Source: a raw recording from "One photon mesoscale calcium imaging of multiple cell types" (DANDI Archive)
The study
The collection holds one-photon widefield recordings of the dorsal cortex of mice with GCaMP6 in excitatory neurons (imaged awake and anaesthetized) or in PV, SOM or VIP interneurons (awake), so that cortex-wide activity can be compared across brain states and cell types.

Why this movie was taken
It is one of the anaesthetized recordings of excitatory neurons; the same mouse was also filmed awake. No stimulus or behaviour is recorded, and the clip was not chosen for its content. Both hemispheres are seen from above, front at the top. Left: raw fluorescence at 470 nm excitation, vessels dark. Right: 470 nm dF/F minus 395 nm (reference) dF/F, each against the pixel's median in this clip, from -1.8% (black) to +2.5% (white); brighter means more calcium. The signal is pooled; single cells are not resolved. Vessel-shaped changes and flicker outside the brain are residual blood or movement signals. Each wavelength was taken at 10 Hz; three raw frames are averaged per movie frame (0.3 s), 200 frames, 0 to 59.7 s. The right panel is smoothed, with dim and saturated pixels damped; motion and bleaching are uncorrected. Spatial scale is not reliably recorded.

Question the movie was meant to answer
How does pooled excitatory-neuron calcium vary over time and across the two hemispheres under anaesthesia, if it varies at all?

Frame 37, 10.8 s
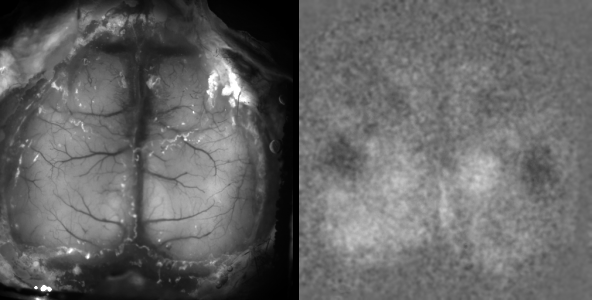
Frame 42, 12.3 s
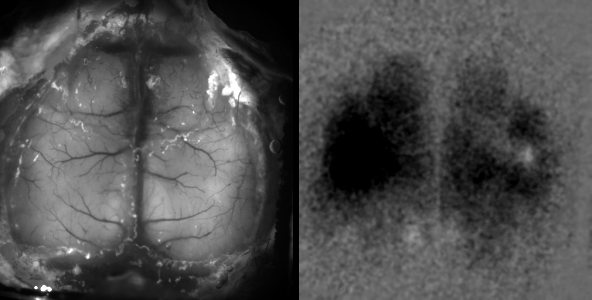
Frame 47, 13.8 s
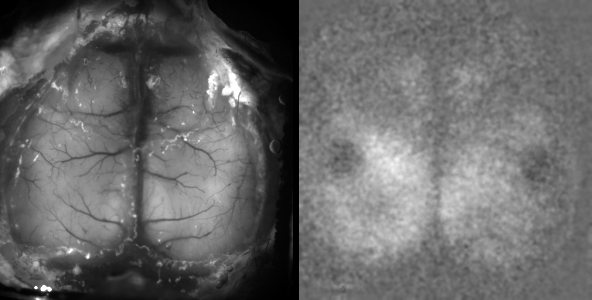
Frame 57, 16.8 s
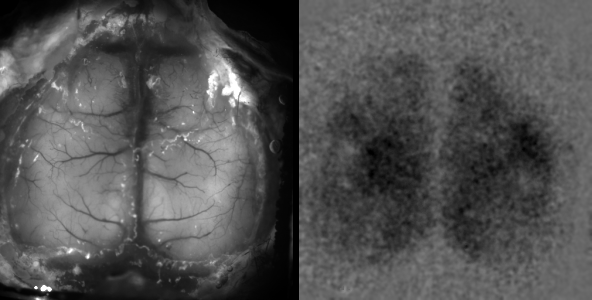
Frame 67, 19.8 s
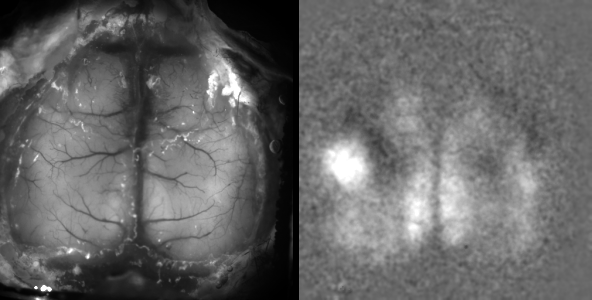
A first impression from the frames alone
A fixed, mirrored central hub peaks in many broad active phases and can light up one frame early. The notes stress shifting start sites. In the close-ups, however, the central peak of the broad phases keeps returning to nearly the same place. On the right it appears at 10.8, 29.4, 36.6, 44.1 and 54.3 s, and on the left at 29.4, 44.1 and 57.9 s. At 25.5 s a tiny isolated right spot appears at this position while only the frontal-to-lateral arcs are otherwise strongly active. The broad phase follows one frame later. Established knowledge: excitable cortical sites can act as preferred relays for up states. Inference: lateral bursts may reach posterior and medial cortex through this relay rather than by continuous spread.

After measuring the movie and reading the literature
Central cortical "relay" usually trails, not leads
In one minute of film from one anaesthetized mouse, a mirrored central zone of cortex was the brightest place in about half of the broad waves of activity, but it was usually brighter than average just after a wave's peak rather than just before it, so there is no evidence that it relays the wave.

The test that would settle the relay idea, a lead at the raw 10 Hz rate plus silencing the site, cannot be run on this movie. At 0.3 s the average result is against it. The central lag also fails to repeat clearly in another anaesthetized mouse.

Under anaesthesia this cortex passes through lateral and frontal arcs, retrosplenial flashes and broad active phases. A central zone does recur: the brightest point lies in a mirrored central box in 13 of 25 broad events on the left and 14 on the right (11 at full resolution), against 20-25% in surrogates with the same amplitude and covariance. The box was drawn after seeing the maps. It is not one compact spot: positions scatter by 24 px and include two neighbouring mirrored sites.

The early right spot at 25.5 s is real, starts a frame earlier, and there precedes right posterior cortex. Lateral and frontal cortex were already active. Right-sided local maxima precede 7 of 25 events, more than chance; the left does so in 3, not above chance. This is the best evidence for the reader.

On average the order is opposite. Site B is above the cortex-wide level before the peak in 6 (left) and 11 (right) of 25 events, and after it in 19 and 18. Its lag is negative on both sides, in both halves of the clip, in 470 nm alone and after decay correction. Moving B one frame earlier makes the measure clearly positive, so a real one-frame lead would be seen.

I first read this as a late switch-off. A further check narrows that: after events every sampled region tends to exceed retrosplenial cortex, and B fades no later than lateral or frontal cortex. Late rise is weak too. What is seen is an average lag; its cause and the area's identity are untested.

SLC02 shows it only weakly at a matched position, SLC07 not at all, and the same mouse awake not at all. Three-frame averaging hides faster order, and detrending and per-clip baselines alter levels.

The record reports nothing on this. The nearest paper, PMC8055070, already describes preferred somatosensory wave centres, including a bilateral sink or source. Left as new is a possible average lag in one clip. The finding stands as a recurring central zone, not as a relay.

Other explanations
Relay igniting posterior and medial cortex: tests needed are a lead in raw 10 Hz data and silencing the site. Neither can be run here; at 0.3 s the average result is against it, with right-side exceptions. About 8%.
Slow local calcium decay rather than network order: first-order correction for decay weakens but does not abolish the lag. A true decay constant is unknown. About 20%.
Gain, expression or illumination map alone: covariance-matched surrogates give about half the observed concentration. About 5%.
Blood signal or movement: no measurable shift and the lag is in 470 nm alone, but 470 nm is itself blood-sensitive. About 5%.
Processing: three-frame averaging hides order below 0.3 s and can merge sequential activity; the per-clip median and my 15-frame Gaussian detrend change levels; 60 s supplies only 25 events. These could blur or exaggerate the order but do not obviously create a mirrored zone.
Two neighbouring sites merged by the reader: supported by positions, compatible with the best explanation.

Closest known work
Nearest: PMC8055070 (passages opened): voltage imaging in pentobarbital mice; preferred locations of sources, sinks and saddles, sources mostly in primary sensory cortex; mode 5 is a bilateral somatosensory sink (or source). Same: preferred bilateral somatosensory sites under anaesthesia. Differs: phase-velocity fields in voltage, not calcium maxima. Left as new: only the possible average lag of a central calcium zone in one clip.
PMC5401891 (passages opened): three slow-wave motifs, two starting in somatosensory cortex. Differs: origin, not trailing.
PMC7835516 (passages opened): rat isoflurane bursts with shifting focal onsets, mirrored in 138/170. Differs: rat, OGB-1.
PMC11116703 (passages opened): calcium ICA; retrosplenial and somatosensory components prevail in deep anaesthesia. Differs: occurrence, not order.
PMC5328594 (passages opened): GCaMP motifs and hindlimb seed maps. Differs: no lag ranking in passages read.
PMC7189682 (passages opened): GCaMP6f slow-wave origin and excitability maps, one hemisphere, ketamine. Differs: this site not tested in passages read.

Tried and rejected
Single fixed hub: rejected by scatter and two sites. Early central ignition as a rule: rejected at 0.3 s. Amplitude map alone: rejected. My own first reading that B outlasts the rest of cortex: withdrawn, since other sites also exceed retrosplenial after events and B's half-fall is not later than lateral or frontal. Deconvolution did not make B a leader. Searches for a late limb site found no direct report, which is weak evidence.

